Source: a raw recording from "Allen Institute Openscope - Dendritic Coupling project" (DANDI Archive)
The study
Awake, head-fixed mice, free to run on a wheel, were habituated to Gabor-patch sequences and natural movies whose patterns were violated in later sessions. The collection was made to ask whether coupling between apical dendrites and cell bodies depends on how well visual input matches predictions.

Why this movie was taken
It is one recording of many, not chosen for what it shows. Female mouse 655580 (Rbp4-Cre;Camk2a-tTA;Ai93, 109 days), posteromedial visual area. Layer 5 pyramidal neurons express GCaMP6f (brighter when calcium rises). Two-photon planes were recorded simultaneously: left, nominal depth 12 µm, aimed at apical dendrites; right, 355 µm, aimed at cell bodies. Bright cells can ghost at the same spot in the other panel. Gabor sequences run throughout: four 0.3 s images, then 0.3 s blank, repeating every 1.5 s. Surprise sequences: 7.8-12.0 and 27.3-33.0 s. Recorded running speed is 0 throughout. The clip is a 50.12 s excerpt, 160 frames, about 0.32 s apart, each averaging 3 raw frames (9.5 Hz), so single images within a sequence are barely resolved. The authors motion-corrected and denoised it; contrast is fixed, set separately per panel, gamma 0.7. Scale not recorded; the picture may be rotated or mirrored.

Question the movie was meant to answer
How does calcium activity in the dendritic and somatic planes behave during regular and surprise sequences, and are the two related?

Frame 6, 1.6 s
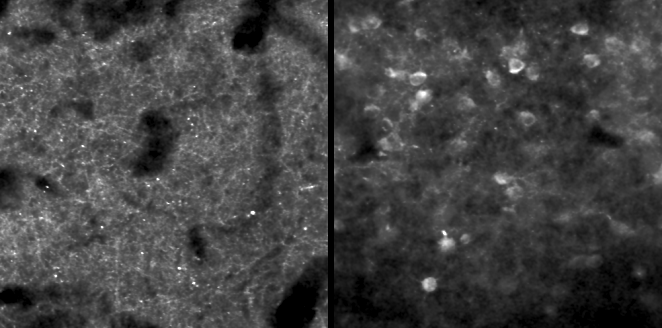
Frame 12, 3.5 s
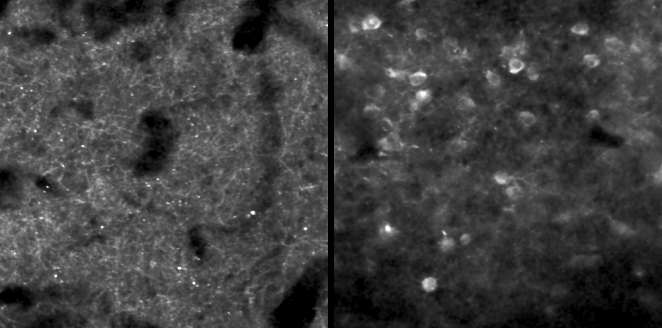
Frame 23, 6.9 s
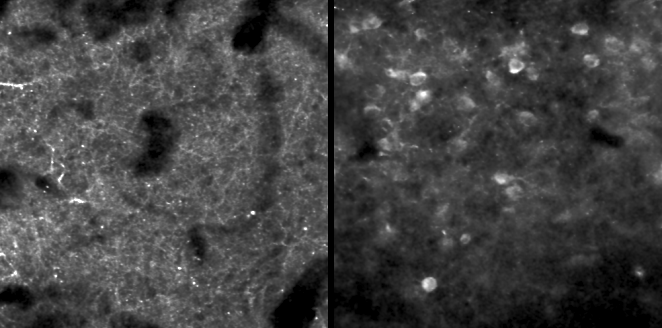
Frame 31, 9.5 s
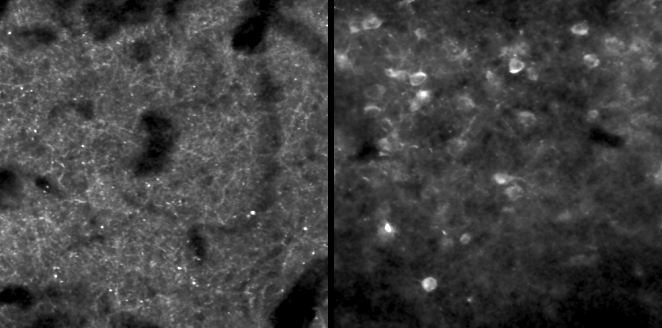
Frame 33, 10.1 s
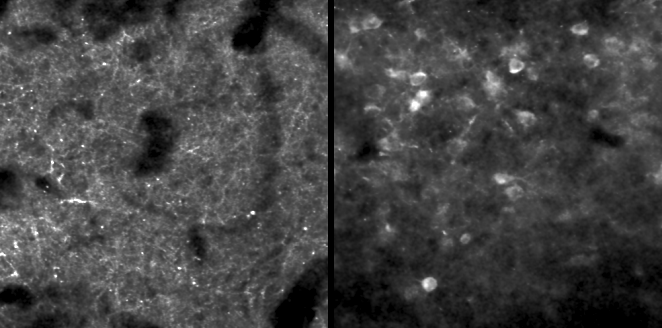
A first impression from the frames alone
Recurring dendritic branches return at the same phase of the 1.5 s sequence. The notes report recurrence but not its spacing. One segment peaks at 1.3 and 2.8 s (1.5 s apart), one branch group at 2.5 and 14.5 s (12.0 s), another at 6.9 and 9.8 s (about 2.9 s), and the odd edge-cut branch at 6.9 and 30.9 s (24.0 s). All are whole multiples of 1.5 s to within about one frame. Some somata behave similarly: the diffuse upper soma at 10.1 and 34.0 s, the soma at the outer end of the elongated vessel at 1.3 and 46.0-46.3 s, and the small lower-edge soma at 30.3-30.6 and 45.4-45.7 s. Branches and cells may each have a preferred image, which would explain apparently spontaneous events before and during surprise. Exceptions are the lower-corner soma (6.6 and 14.8-15.1 s), the elongated soma (2.2 and 20.8-21.1 s), and the branch set at 34.4 and 35.6 s. Most comparisons have only two events, and a one-frame tolerance is a large part of the cycle.

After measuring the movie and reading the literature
Some cells fire at preferred moments of repeating images
While an awake mouse watched a repeating 1.5 s picture sequence, some deep-layer cell bodies in a higher visual area (5 of 12 with enough events) tended to fire at the same moment of the sequence each time; for the surface dendrites, where this was first noticed, the evidence is weak and did not repeat in other movies.

The claim was made about dendrites, and there it holds only weakly. The mouse saw four images and a blank, repeating every 1.5 s; the reader saw branches light up again after whole multiples of that time and proposed preferred images. Full-session traces and image identities, which would settle it, are not available here.

The events are real. By half-rise time, five of five named branches return at similar phases (cosine 0.92), including one apparently listed as an exception. But they were chosen by eye, four have only two events, and a sixth structure is not locked. I therefore segmented all active regions blindly, with a null that shifts whole cycles and keeps synchrony. None of 18 dendritic regions with three or more events is individually locked. Together they give cosine 0.17, p = 0.017, falling to 0.056 without possible ghosts; the best period is 0.98 s; and none of three other Gabor movies repeats it, two with ample power. Part of the named branches' agreement is a phase shared across the plane: it largely survives swapping events between them (0.57 of 0.92). A 50 s excerpt could produce this by chance.

Somata are different. In this clip 26 regions give cosine 0.40, p = 0.0002; 5 of 12 with three or more events are individually locked, one after Bonferroni. The best period is 1.5 s with or without the best cell, and swapping events between cells abolishes the effect, so phases are cell-specific. It repeats clearly in one of three other Gabor movies, depends on one cell in the second, is marginal in the third, and is absent in two of two natural-movie clips. Denoising and averaging are unlikely causes: a denoised natural movie lacks it and a non-denoised Gabor movie has it.

One soma fired 14 times within a 0.22 s window of the cycle (images). Found at the same place five days later, it was locked again, 9 of 10 events within 0.20 s, but about half a cycle away. That fits image preference if positions were redrawn, as in the predecessor dataset, but it is one cell and the redraw is assumed. It also fired in 4 of 7 surprise cycles against 9 of 26 regular ones, so it is not specific to the regular fourth image. Locking is seen; its cause is inferred.

Cells preferring sequence elements are known in V1 layer 2/3 (PMC10849505), and orientation is decodable from layer 5 somata and dendrites with this kind of stimulus (PMC10860604). What remains new is an instance in some PM layer 5 somata.

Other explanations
1. Chance with selected pairs. Somata: unlikely (p = 0.0002; p = 0.005 after dropping the top three). Dendrites: open, about 35%.
2. One phase shared by the whole superficial plane (global drive or onset response) instead of branch preference. Somata: not supported (pooled p = 0.40; swap cosine 0.00). Main dendrites: partly true: pooled phase non-uniform (R = 0.24, p = 0.009) and swapped events keep cosine 0.57 of 0.92 among the five named branches. About 25% as main cause in dendrites.
3. Crosstalk from somata. Named branches have branch shapes not seen in the somatic panel, but removing same-spot correlated regions drops the blind dendritic result to p = 0.056. Cannot be excluded for the blind result.
4. Denoising, averaging or excerpting. Averaging 3 raw frames blurs timing by about 0.3 s but creates no 1.5 s period; denoising could spread events in time, but the same mouse's denoised natural movie shows no locking and the non-denoised 641331 movie does. Under 5% for somata. Excerpting matters more: 50 s gives 2-3 events per branch, so chance runs are likely and the dendritic result could be one.
5. Intrinsic 1.5 s rhythm. Unlikely: absent in natural movies; the best cell skips cycles and returns in phase.
6. Fixed response to the blank or to elapsed time. Argued against by one cell's phase change between sessions; not tested in others.

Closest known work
Nearest: PMC10849505 (opened). Layer 2/3 V1 somata shown ABCD sequences give 'unique responses to each element', with stimulus-selective cells and 'time fields'. Same: single cells prefer sequence elements. Differs: V1, layer 2/3, gratings, no dendrites. Left as new: only that some layer 5 somata in PM do this with Gabor sequences, in a 50 s clip, with one cell compared over 5 days.
PMC10860604 (opened): same kind of A-B-C-D/U-G sequence, layer 5 somata and distal dendrites, V1; orientation decodable late in the sequence. Differs in area and averaged analysis.
PMC10192216 (opened): Gabor positions constant within and redrawn between sessions.
PMC6974354 (opened): V1 layer 5 tufts highly coupled to somata, and some neurons orientation-selective; would predict tuft preferences. Gratings, no sequence.
PMC11677229 (abstract only): tuft events become stimulus-selective with learning in barrel cortex.

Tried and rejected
Tests needed and not possible here: phase over the full session, image and orientation identity, spontaneous periods. These would decide the dendritic claim and the cause.
- Dendrites: 0 of 18 individually locked; main p = 0.001-0.013 over eight detection settings with independent jitter, but 0.056 without ghost candidates. P114 dendrites varied from 0.003 to 0.13; 662470 never significant.
- False-positive check: natural-movie dendrites give 7 of 71 regions at p < 0.05, so single-region hits are not evidence.
- Named two-event somata are not significant alone: vessel-end p = 0.24; lower-edge soma, four events, p = 0.064; upper soma, three events, p = 0.044.
- P114 somata without the best cell: best period 2.20 s.
- Event rate in surprise v regular, corrected (a check's dendritic figure used the wrong movie): dendrites 1.62 v 2.63 per s, somata 2.38 v 2.10; no significance test was made.
- The other soma matched across days was not locked.
- Segmentation: first run gave no output, second chained 254 components into 13 groups; changed to average linkage before any phase result was seen.
- Last literature search refused.

